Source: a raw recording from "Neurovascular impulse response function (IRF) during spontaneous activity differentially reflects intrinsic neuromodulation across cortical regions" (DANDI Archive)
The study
The authors image the dorsal cortex of awake, head-fixed mice during spontaneous activity to ask whether the coupling between neuronal activity and blood vessels depends on neuromodulation and arousal, and how it differs across cortical regions.

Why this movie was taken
It is one of many resting recordings, not chosen for what it shows, so it may be uneventful. Female Thy1-jRGECO1a mouse with a GRAB-ACh sensor; no stimulus. Wide-field view of one of two imaged hemispheres, front up, midline at left; single cells are not resolved. Four simultaneous panels of the same field, brighter meaning more, left to right: neuronal calcium (jRGECO1a dF/F), acetylcholine (GRAB-ACh dF/F), total hemoglobin change (blood volume), deoxyhemoglobin change. Vessel outlines or dimming in panels 1-2 can be artefacts. Processed change-from-baseline movies, smoothed, two frames averaged into one, about 0.2 s apart, 0 to 37.2 s; contrast is fixed per panel; no motion or bleaching correction was added. Black is outside the brain mask; scale not recorded. Pupil diameter (run median 0.24 of eye diameter) was 0.18-0.20 from about 6 to 16.5 s, then 0.26-0.32 to the end, largest near 20 s; whisking stayed low (0.04-0.12; run maximum 1.00).

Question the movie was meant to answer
How do calcium, acetylcholine and hemoglobin signals vary over space and time, and how, if at all, do they relate to each other and to pupil size?

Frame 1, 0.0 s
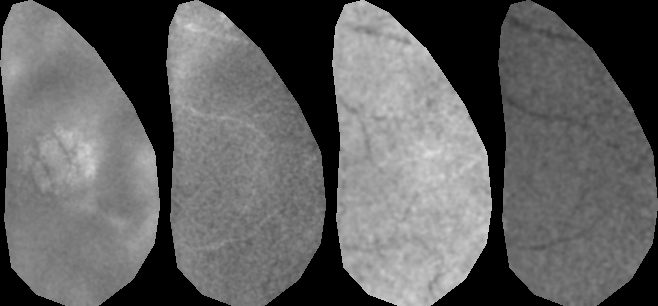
In this awake, resting mouse, excitatory cortical neurons, the basal forebrain cholinergic axons that innervate them and the pial and parenchymal vessels that supply them are being followed together. Thy1-driven jRGECO1a reports calcium pooled over many neurons and their processes, while GRAB-ACh reports extracellular acetylcholine. From other work, active neurons and astrocytes relax arteriolar muscle within about a second or two, so total hemoglobin rises and the oversupply of oxygenated blood washes out deoxyhemoglobin. Acetylcholine, which usually rises with arousal and pupil dilation, can change both neuronal firing and vessel tone. The recording asks whether that coupling holds across regions and arousal states.

At the start, neurons are locally active: calcium is highest in a sharply bounded mid-hemisphere patch, probably limb somatosensory cortex, with weaker activity along the lateral edge and the anterior midline. Acetylcholine is instead highest in frontomedial cortex, so the two maps differ. Blood volume is more even, with a modest high spot lateral to the calcium patch, and deoxyhemoglobin is nearly uniform except for lower values along large vessels, probably draining veins. Because blood lags neurons, this hemoglobin pattern probably reflects earlier activity; one frame cannot show coupling. The fine lines in the calcium and acetylcholine maps follow vessels and may be absorption artefacts.

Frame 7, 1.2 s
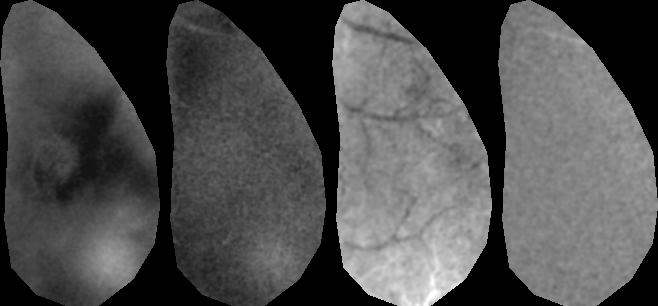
Neighbouring cortical areas are moving in opposite directions, as expected of spontaneous activity in a quiet animal. Neurons in the limb patch fall silent within about 0.2-0.4 s. From 0.6 s calcium drops in lateral cortex, and by 1.0 s the trough reaches medially and forward across somatosensory cortex, probably a shared withdrawal of synaptic drive (a down-state-like lull). The limb patch's core begins to recover by 1.2 s. Meanwhile neurons in a posterior area, probably visual cortex, become active from 0.4 s.

Acetylcholine falls most in frontomedial cortex, reversing its initial high there, so cholinergic release has probably slackened. A weak posterior rise overlies the calcium focus, so local release or optical crosstalk could explain it.

Blood volume climbs at the posterior margin along branching vessels, probably dilating pial arteries, but it starts almost with the calcium and lies partly behind it, so it need not be its response. Elsewhere volume eases by roughly half a micromolar from 0.6 s, over frontal as well as silent sensory cortex, so the lull has no trough of its own. Deoxyhemoglobin rises nearly everywhere, suggesting an earlier oxygen-rich washout is ending.

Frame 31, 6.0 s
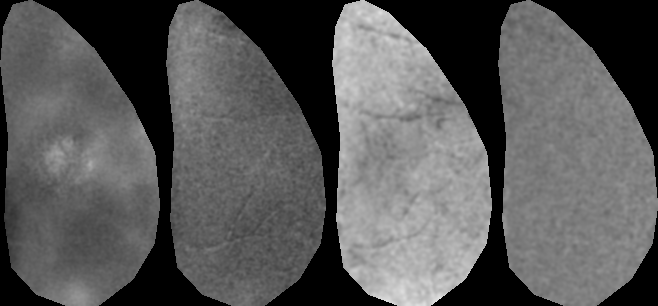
Limb-area neurons fire in brief bursts separated by deep silence, and frontal cholinergic release rises with them. They ignite at 1.4 s, stay mostly silent from 2.0 to 3.6 s while activity flares at changing sites in lateral cortex, probably face and whisker areas, burst at 3.8-4.0 s with a lateral extension, sink again and rebound at 5.8 s, breaking into small foci by 6.0 s. Local recurrent drive plus a shared thalamic or neuromodulatory push could time these bursts.

Frontomedial acetylcholine is low in the lulls (2.2-3.6, 4.8-5.4 s) and surges within about 0.2 s of each burst (1.4-1.6, 4.0-4.2, 5.8 s), although the pupil hardly changes. The surges have no limb-shaped patch, so crosstalk is unlikely.

Blood volume drops across the hemisphere for a frame or two at or just before each burst (1.4, 4.0, 5.6 s), too early to be a response; a small body or brain movement could explain the dip and perhaps the burst. More slowly, volume rises to a high at 4.8 s while deoxyhemoglobin falls from its 4.2 s peak to a low near 5.2-5.6 s, which fits washout by fresh blood.

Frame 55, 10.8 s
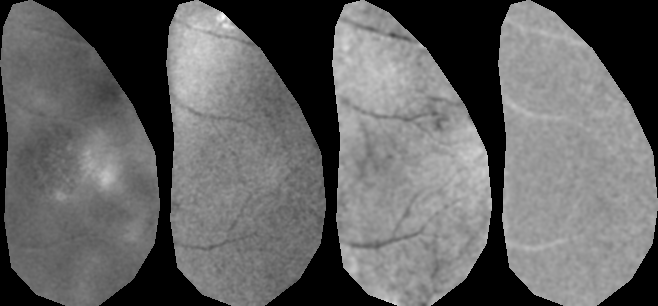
Neurons now alternate between the limb area and lateral cortex. At 6.8 s limb activity spreads laterally into neighbouring somatosensory cortex, then collapses by 7.2 s as the lateral edge fires. A weaker limb flicker comes at 8.4 s. By 9.2 s two lateral areas fire strongly, probably face or whisker fields, while the limb patch falls to a deep trough, and by 10.2 s the lateral edge flares hardest, with frontal neurons active too; activity returns just beside the limb patch by 10.8 s. Recurrent drive with shared inhibition or thalamic input could explain this.

Frontomedial acetylcholine rises with the limb at 6.8 and 8.4 s and is lowest from 9.4 to 10.0 s. It then leaps at 10.6 s although limb neurons barely recover and the pupil stays small, so it can vary without dilation or a limb burst. It is also still low at 10.0-10.2 s while frontal neurons are active. Faint sensor rises over the lateral foci may be crosstalk.

Blood volume dips everywhere at 8.2-8.4 s and at 10.6 s, each time regaining much of the loss within 0.2 s, too fast for local neurovascular control. Its lateral rise at 10.8 s overlaps earlier firing, but deoxyhemoglobin shows no matching local washout.

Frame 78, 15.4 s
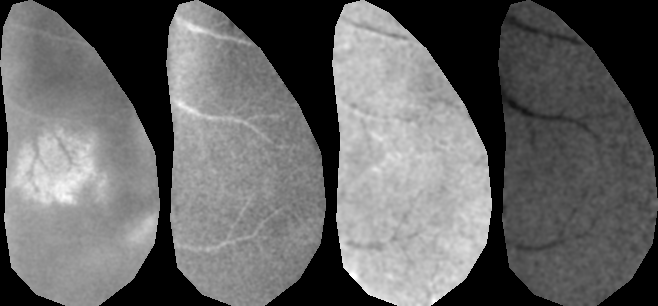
Limb-area neurons swing from deep silence to their strongest burst so far, and local vessels now give the best candidate response. Somatosensory cortex quietens broadly by 11.6 s; at 12.4 s the limb patch is in a trough while lateral cortex fires. By 13.2 s limb neurons burst together, probably as a rebound from a down-state-like lull, stay active to 14.0 s, weaken, then re-ignite over a wider area by 15.4 s.

Blood volume is still low over the patch at 13.2 s. It starts to gain on its surround at about 13.6-13.8 s, and by 14.4-14.6 s branching vessels there stand out, the patch having gained about 0.6 uM over the surrounding cortex. That place and a lag of roughly 0.5-1.4 s fit arteriolar dilation, on top of a simultaneous hemisphere-wide rise. Deoxyhemoglobin then drops everywhere, most along probable draining veins, at 15.4 s; washout may contribute, but its breadth is not local.

Frontomedial acetylcholine is at its lowest for the burst's first 0.6 s, then leaps at 13.8-14.0 s with the pupil still small. Limb neurons can therefore burst without it, even if the two often rise together.

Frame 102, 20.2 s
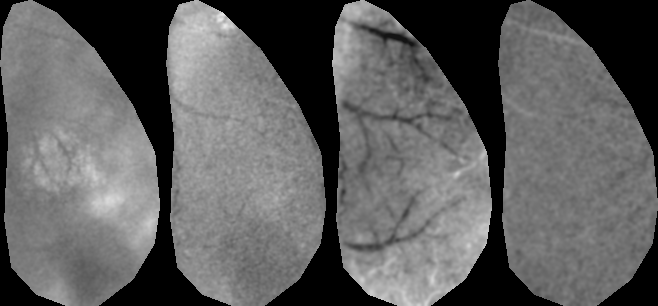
The cortex probably enters a brief arousal episode. From about 15.4 s neurons are active in every region, most in the limb patch and lateral somatosensory cortex, and largely stay so until about 20 s, spanning the pupil's widening. Within it calcium and frontomedial acetylcholine surge together at 16.0-16.2, 17.2-17.4 and 19.2-19.4 s, and both sag at 16.8 s, so a shared ascending drive probably acts on both. The sensor map shows no limb-shaped patch, so calcium crosstalk is unlikely to explain the frontal rise. By 20.2 s limb firing fades and lateral foci persist.

Despite this sustained firing, blood volume does not build up further over the limb patch. It drops at 17.0-17.2 s, chiefly anteriorly and medially, rebounds everywhere by 18.6 s, and drops further by 20.2 s, while posterior cortex and a lateral vessel stay higher. Arousal-linked constriction, perhaps noradrenergic, could contribute, but the first drop takes only 0.2 s, so pulsation or motion is likely too. Deoxyhemoglobin is low from 16.0 to 17.0 s, chiefly frontomedially rather than over the firing neurons, jumps back by 17.6 s, falls again to 19.0 s just after the volume rebound, as washout would, and recovers by 20.2 s.

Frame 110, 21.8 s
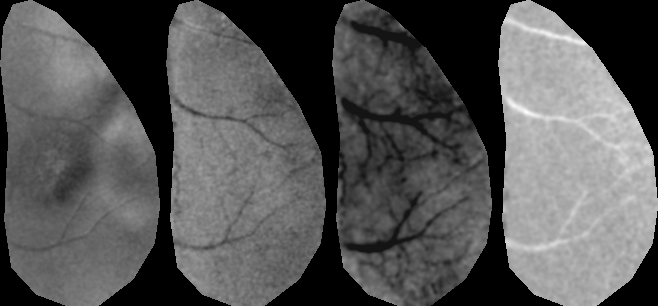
The vessels now probably supply less oxygenated blood across the whole hemisphere. Blood volume falls progressively from about 20.8 s, with posterior cortex following by 21.6 s, and deoxyhemoglobin rises, slowly until 21.2 s and then steeply, most along large, probably draining, veins. Simple volume loss should lower both, so oxyhemoglobin must be falling more. Arteriolar constriction with continued oxygen extraction fits, perhaps noradrenergic after the arousal peak. With no rebound so far, constriction gains support over pulsation, but motion or a residual optical error remains possible.

This fall is not local coupling: it also covers lateral and frontal cortex where neurons are active. Limb neurons fade by 20.8 s, flare briefly in a small core at 21.2-21.4 s, then enter a trough, deepest at the patch's lateral edge.

Frontomedial acetylcholine falls away by 20.8 s and stays at a middling level although the pupil remains fairly wide, ending about 5 s of repeatedly raised release. Dark vessel lines in the sensor map probably reflect changing hemoglobin absorption.

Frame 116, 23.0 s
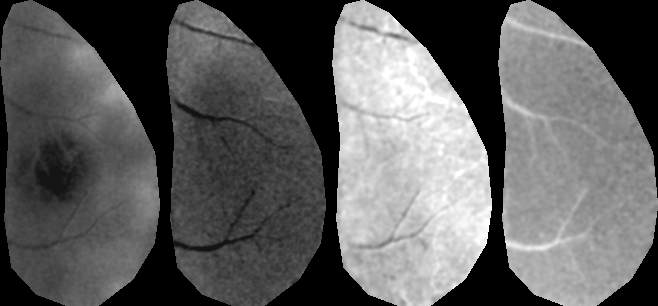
The arteries probably refill the cortex in a rapid, hemisphere-wide dilation. Blood volume bottoms out at 22.2 s, then climbs everywhere to a high by 23.0 s, with fine branching vessels in lateral and frontolateral cortex standing out from 22.6 s, probably pial arteries. Deoxyhemoglobin instead peaks at 22.4–22.6 s and falls by 22.8 s, as expected if fresh oxygenated blood washes out the deoxygenated pool. This quick reversal weakens my earlier support for sustained constriction; the swing may be vasomotion or partly motion.

Frontomedial acetylcholine surges from 22.2 s, peaks at 22.4 s and collapses by 22.8 s while the pupil stays fairly wide. It could aid dilation, but the rise is far broader than the surge. The later sensor fall everywhere may include greater hemoglobin absorption.

Limb neurons recover weakly by 22.2–22.4 s, then sink into deep silence while lateral foci shift. Volume rises by about 3.3 uM over this silent patch, as much as over lateral cortex, so local firing cannot drive it.

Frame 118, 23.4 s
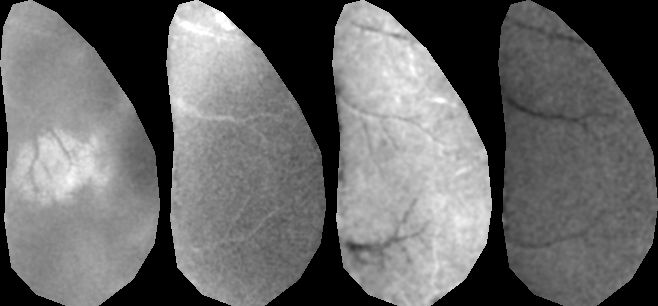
Limb neurons rebound from deep silence into a strong, near-synchronous burst. Their trough begins to lift at 23.2 s, and 0.2 s later calcium is high throughout the sharply bounded patch, with ragged extensions into adjacent somatosensory cortex. Calcium also rises in frontal, posterior and anterolateral cortex while only part of the lateral edge stays near baseline, so this is a broad rise with a limb peak rather than a switch away from lateral areas. Release from a down-state-like lull by shared thalamic or neuromodulatory drive probably explains it.

Acetylcholine rises together with the burst but is highest at the frontal pole and frontomedially, with no limb-shaped patch, so cholinergic release is more likely than crosstalk. Vessel lines in the sensor map turn from dark to bright as deoxyhemoglobin falls, so part of the broader rise may be uncorrected absorption.

Blood volume peaks at 23.2 s, before the burst, then eases, most clearly along the posterior vessel; this burst cannot have driven it. Deoxyhemoglobin drops everywhere and large, probably draining, veins invert from high to low. Oxygenated inflow fits, but such speed keeps pulsation or motion plausible.

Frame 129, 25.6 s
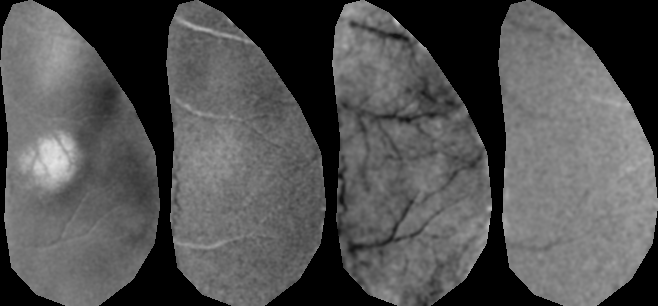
Limb-area neurons complete another cycle. Their burst fades by 24.2 s as lateral cortex becomes active, then a small core re-ignites at 24.8 s within a quieter surround, reaches full strength by 25.0 s and holds as a compact focus to 25.6 s, when lateral cortex is quiet and frontal neurons are modestly active. The tighter focus suggests stronger surround inhibition or more selective thalamic drive.

The frontomedial acetylcholine surge fades from 23.8 s and is gone by 24.8 s, so this limb burst grows without frontal release. A faint, broader sensor rise around it may be crosstalk or reduced hemoglobin absorption.

Blood volume holds a plateau to about 24.4 s, highest posterolaterally, then falls everywhere along branching vessels. Deoxyhemoglobin bottoms at 24.8 s and rises steeply by 25.6 s. The plateau argues against a brief motion jump, and the repeated volume-first sequence favours slow global vessel-tone oscillation, probably arteriolar. After the 23.4 s limb burst the patch gains at most 0.1-0.2 uM on its surround by 25.0 s, so any local response is weak beside the global swing.

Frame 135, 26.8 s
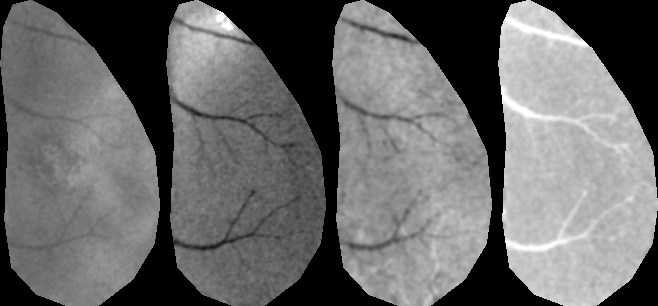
The vessels run through the same hemisphere-wide cycle again. Blood volume stays low until about 26.4 s, then recovers everywhere by 26.8 s, with a branching posterolateral vessel standing out. Deoxyhemoglobin climbs steeply, peaks at 26.4 s and eases. It rises first along lateral vessels, then in the large medial vessels, as expected if deoxygenated blood drains toward the midline sinus, although those early lateral vessels fade and could be arteries. This ordered spread, about 4 s after the previous trough, favours a real oscillation in vessel tone over motion.

Frontomedial acetylcholine surges from 26.0 s, peaks at 26.2 s and remains raised, just after limb firing collapses and while frontal neurons are quiet, so calcium crosstalk cannot explain it. As at 22.4 s, release precedes refilling, but the 23.4 s surge came with volume already high, so a causal link is weak.

Lateral neurons move from a trough at 26.0 s to scattered foci, then broad weak activity by 26.8 s, when the limb patch partly returns.

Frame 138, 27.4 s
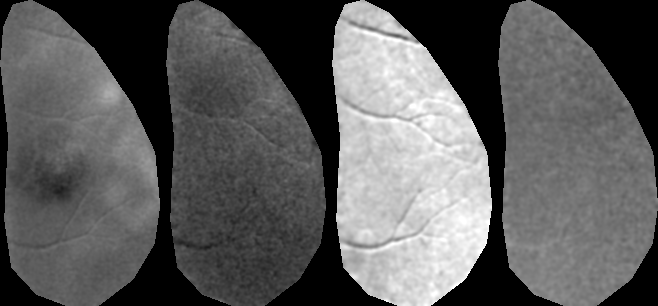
The vessels complete their refilling: blood volume climbs steadily in every region to a high at 27.4 s, led by posterolateral cortex, while deoxyhemoglobin falls and the large, probably draining, veins lose their excess by 27.2–27.4 s. Arteriolar dilation with oxygenated inflow fits this further volume rise with washout, about 4 s after the 23 s one. At 27.4 s the vessels gain paired dark and bright borders, also faint in the calcium map, so a slight brain shift probably occurs; it affects those outlines more than the smooth tissue-wide rise.

Limb neurons drop into deep silence from 27.0 s, while a posterior flare passes and lateral and anterolateral foci become active by 27.2 s. Volume rises over silent and active areas alike, so local firing cannot be its main driver.

Frontomedial acetylcholine fades from 26.8 s and has lost its regional excess by 27.4 s. The sensor falls everywhere, but about twice as far frontomedially, so ending release probably adds to a general fall that may include hemoglobin absorption. Volume keeps rising as release ends; a delayed dilator effect remains possible but unproven.

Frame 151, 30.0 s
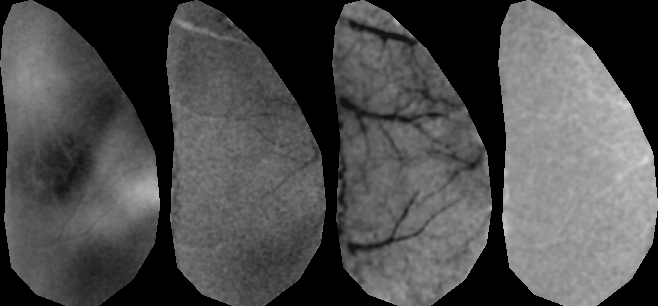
The vessels enter another hemisphere-wide fall in volume, about 4 s after the last. Blood volume eases to 28.0 s, returns to a high at 28.6-29.0 s and drops steeply by 30.0 s. Lateral and medial vessels lose volume together, but deoxyhemoglobin rises about 0.15 s earlier in lateral vessels than in the large medial ones, as expected if deoxygenated blood drains toward the midline. Deoxyhemoglobin is lowest at 29.0-29.2 s, most in probable draining veins, then climbs everywhere, so volume again leads and slow vessel-tone oscillation remains the best explanation.

Limb neurons burst abruptly at 28.0 s, with a lateral satellite at 28.2 s, stay active to 28.6 s, shrink to a core by 29.6 s and fall into deep silence by 30.0 s, while posterolateral and frontomedial neurons fire. Volume falls over all of them, so any local response is masked or weak.

Frontomedial acetylcholine surges with the burst at 28.0 s and is gone by 28.8 s; it stays low at 30.0 s although frontal neurons are active. Bright sensor lines mirror low venous deoxyhemoglobin, probably reflecting absorption.

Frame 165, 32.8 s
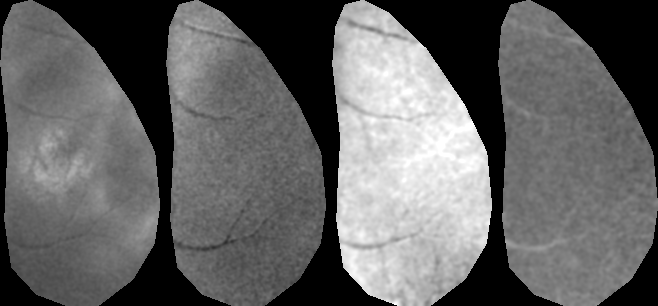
The vessels refill in two steps with a second trough between them. Blood volume stays low to 30.4 s, deoxyhemoglobin peaks at 30.6 s, and volume reaches a partial high at 31.2 s. It then falls back by 32.0 s almost to the earlier low, and climbs about 2.8 uM everywhere by 32.8 s, most in branching lateral vessels, probably dilating arteries. Deoxyhemoglobin clears from the large medial veins slightly after the lateral vessels, as expected if washout reaches them last, and makes a smaller second peak at 32.4 s. My simple 4 s volume oscillation was therefore too regular.

Limb neurons stay in a trough from 30.8 to 31.8 s while frontal activity persists, then burst abruptly at 32.0 s, peak at 32.2 s, narrow to a horseshoe-shaped focus by 32.4 s and fade by 32.8 s. Volume loses another 1 uM in the burst's first frame, too fast for vessel tone, so a small movement could underlie both. The later climb is too widespread to be this burst's local response.

Frontomedial acetylcholine surges at 30.4 s, despite weak limb activity and greater hemoglobin absorption, and again with the burst at 32.0-32.4 s. Volume rises soon after both; rapid dilation or a shared brainstem drive could explain this, but causation remains unproven.

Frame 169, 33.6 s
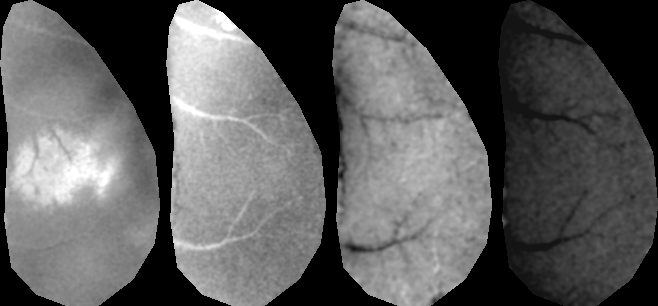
Limb-area neurons rebound from deep silence into one of their strongest bursts. They lie in a trough at 33.0-33.2 s while activity flares along the anterolateral, then posterolateral cortex; calcium rises weakly and broadly at 33.4 s, then fills the sharply bounded patch and its lateral extension by 33.6 s. So abrupt a filling suggests a shared thalamic or recurrent drive recruiting neurons released from a down-state-like lull, much as at 23.4 s.

Frontomedial acetylcholine is spent by 33.0 s but surges with the burst, highest at the frontal pole and without a limb-shaped patch, favouring cholinergic release over crosstalk. Falling hemoglobin absorption probably inflates its hemisphere-wide part and brightens the vessel lines.

Blood volume peaks at 33.0-33.2 s and is already falling before the burst, so these neurons did not drive that peak. Deoxyhemoglobin falls throughout, most in the large medial, probably draining, veins, fitting washout followed by emptying, though motion may add. This release coincides with falling volume, further weakening the release-then-refilling link.

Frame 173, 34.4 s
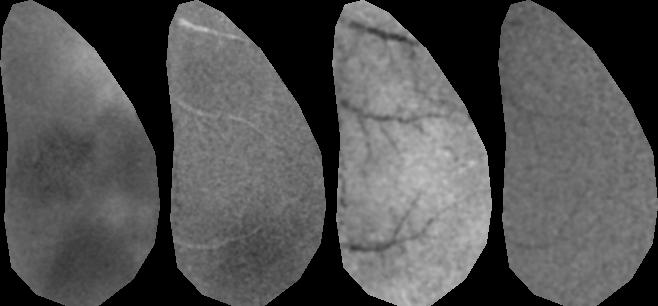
Limb-area neurons push their burst to a peak at 33.8 s, then shut down fast: calcium shrinks to a medial core by 34.0 s, leaves scattered remnants at 34.2 s and falls into a trough by 34.4 s. Lateral neurons become more active as the core fades, then activity shifts to anterolateral cortex while posterior neurons fall silent. Synaptic inhibition or lost thalamic drive could end the burst this abruptly.

Frontomedial acetylcholine drops by 34.0 s, so release is again brief. A sensor trough overlies the quiet posterior neurons, which could be lower local release or calcium crosstalk.

Deoxyhemoglobin rises steadily to near uniformity and the large veins lose their deficit, probably as washout ends. Their volume falls by 34.2 s, more than that of the tissue between them. By 34.4 s volume is highest just lateral to the limb patch, but it was already highest there at the 33.2 s peak. The patch gains nothing on its surround after the burst, so no local response shows, although a global fall could mask one.

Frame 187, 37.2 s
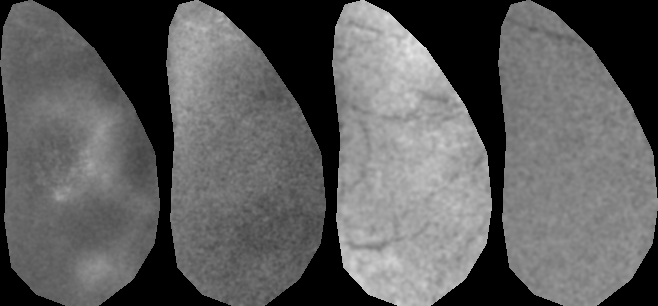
The vessels complete one more hemisphere-wide trough and refill, then dip suddenly. Blood volume sags by 35.4 s, climbs to a partial high at 36.4 s, falls at 37.0 s, deepest along the medial margin, and is back by 37.2 s. Deoxyhemoglobin peaks at 35.8 s, lingers in the large, probably draining, veins at 36.2 s and clears by 36.8 s, so volume-led oscillation with washout still fits the slow part, now at a longer interval.

Limb neurons rebound weakly at 35.6 s and fall silent again while lateral areas fire near 36.0 s. An anterolateral area fires strongly at 36.8 s, then limb neurons and their lateral extension burst at 37.0 s. By 37.2 s the patch's centre is quiet and only its lateral and posterior borders and posterior cortex stay active; strong feedback inhibition could end the burst this fast.

Frontomedial acetylcholine is low at 35.4 s, rises with the weak rebound at 35.6 s, sinks to 36.6 s, then surges with the burst at 37.0 s. Burst, surge and volume dip share a frame, so a small unrecorded body movement could link them. The slow refilling starts before that surge, so strong release is not needed for it, and release varies while the pupil stays fairly wide.

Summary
Calcium, acetylcholine and hemoglobin share fast hemisphere-wide events but differ in where they are strongest. Limb-area neurons, probably somatosensory, move between deep silence and abrupt, sharply bounded bursts (1.4, 3.8, 13.2, 23.4, 28.0, 32.0, 33.6, 37.0 s). From about 15.4 to 20 s neurons are active in every region as the pupil widens. Shared thalamic or ascending drive and rebound from down-state-like lulls probably shape this.

Acetylcholine changes most in frontomedial cortex, usually surging with limb bursts, with small pupils (6.8 s) and larger ones (17.2, 19.2, 33.6 s). Exceptions run both ways: surges with little limb firing (10.6, 22.4, 26.2, 30.4 s) and bursts without one (early 13.2, 25.0 s).

Blood volume and deoxyhemoglobin change mostly hemisphere-wide. After pupil dilation their swings roughly double: volume troughs near 22.2, 26, 30.2, 32.0 and 35.4 s alternate with refilling, and deoxyhemoglobin follows inversely about 0.4 s later. Vessel-tone changes with washout fit the slow swings. One-frame volume drops that coincide with bursts (1.4, 17.0, 23.4, 32.0, 33.6, 37.0 s) are too fast for that and suggest movement or pressure changes.

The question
This movie answers it partly. Calcium is regional, acetylcholine mainly frontomedial, hemoglobin largely global. Averaged over the hemisphere, calcium and acetylcholine rise together without lag (correlation about 0.86), though shared optical errors may inflate this. Local neurovascular coupling is weak but detectable: once the hemisphere-wide signal is removed, volume follows local calcium by about 0.8 s (correlation 0.23, above shuffled levels), as it does after 1.0-1.4 s in three other recordings of this study. The clearest single case is the limb patch's 0.6 uM gain on its surround after the 13.2 s burst; local responses after most later bursts are weak or absent. Acetylcholine often precedes refilling, but surges at 23.4 and 33.6 s meet falling volume. Release varies at both small and larger pupil sizes. Larger hemoglobin swings follow dilation, but one transition cannot prove arousal dependence.

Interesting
1. Limb and lateral neurons rise together overall (correlation about 0.6), yet oppose each other once activity in the rest of cortex is accounted for (about -0.35; visible at 9.2 and 12.4 s). A common drive plus local competition could explain this; the pattern is moderately certain, the mechanism speculative. Test partial and lagged correlations across recordings, then silence one area optogenetically.

2. Limb bursts, acetylcholine surges and sudden volume dips often share a frame, the dip sometimes deepest along the medial margin (1.4, 4.0, 17.0, 28.0, 32.0, 37.0 s). Small body movements, known to drive much spontaneous hemodynamic signal in awake mice (PMC8802326), could cause all three, but only whisking was recorded and it stayed low. The coincidence is fairly certain, the cause a guess. Record limb and trunk movement, respiration and brain motion.

3. Volume and deoxyhemoglobin cycle out of phase, irregularly, every 2-5 s after about 22 s, and deoxyhemoglobin changes about 0.1-0.2 s later in large medial vessels than in lateral ones, as drainage toward the midline predicts. Vasomotion or noradrenergic tone could drive this. Record arteriole diameter and blood pressure, and block adrenergic receptors.

4. The frontomedial surges are more regional than expected, because cholinergic axons elsewhere are broadly synchronised across dorsal cortex (PMC10238096). Uneven sensor expression or hemoglobin absorption could exaggerate the map. Compare with a ligand-insensitive sensor and cholinergic-axon calcium.

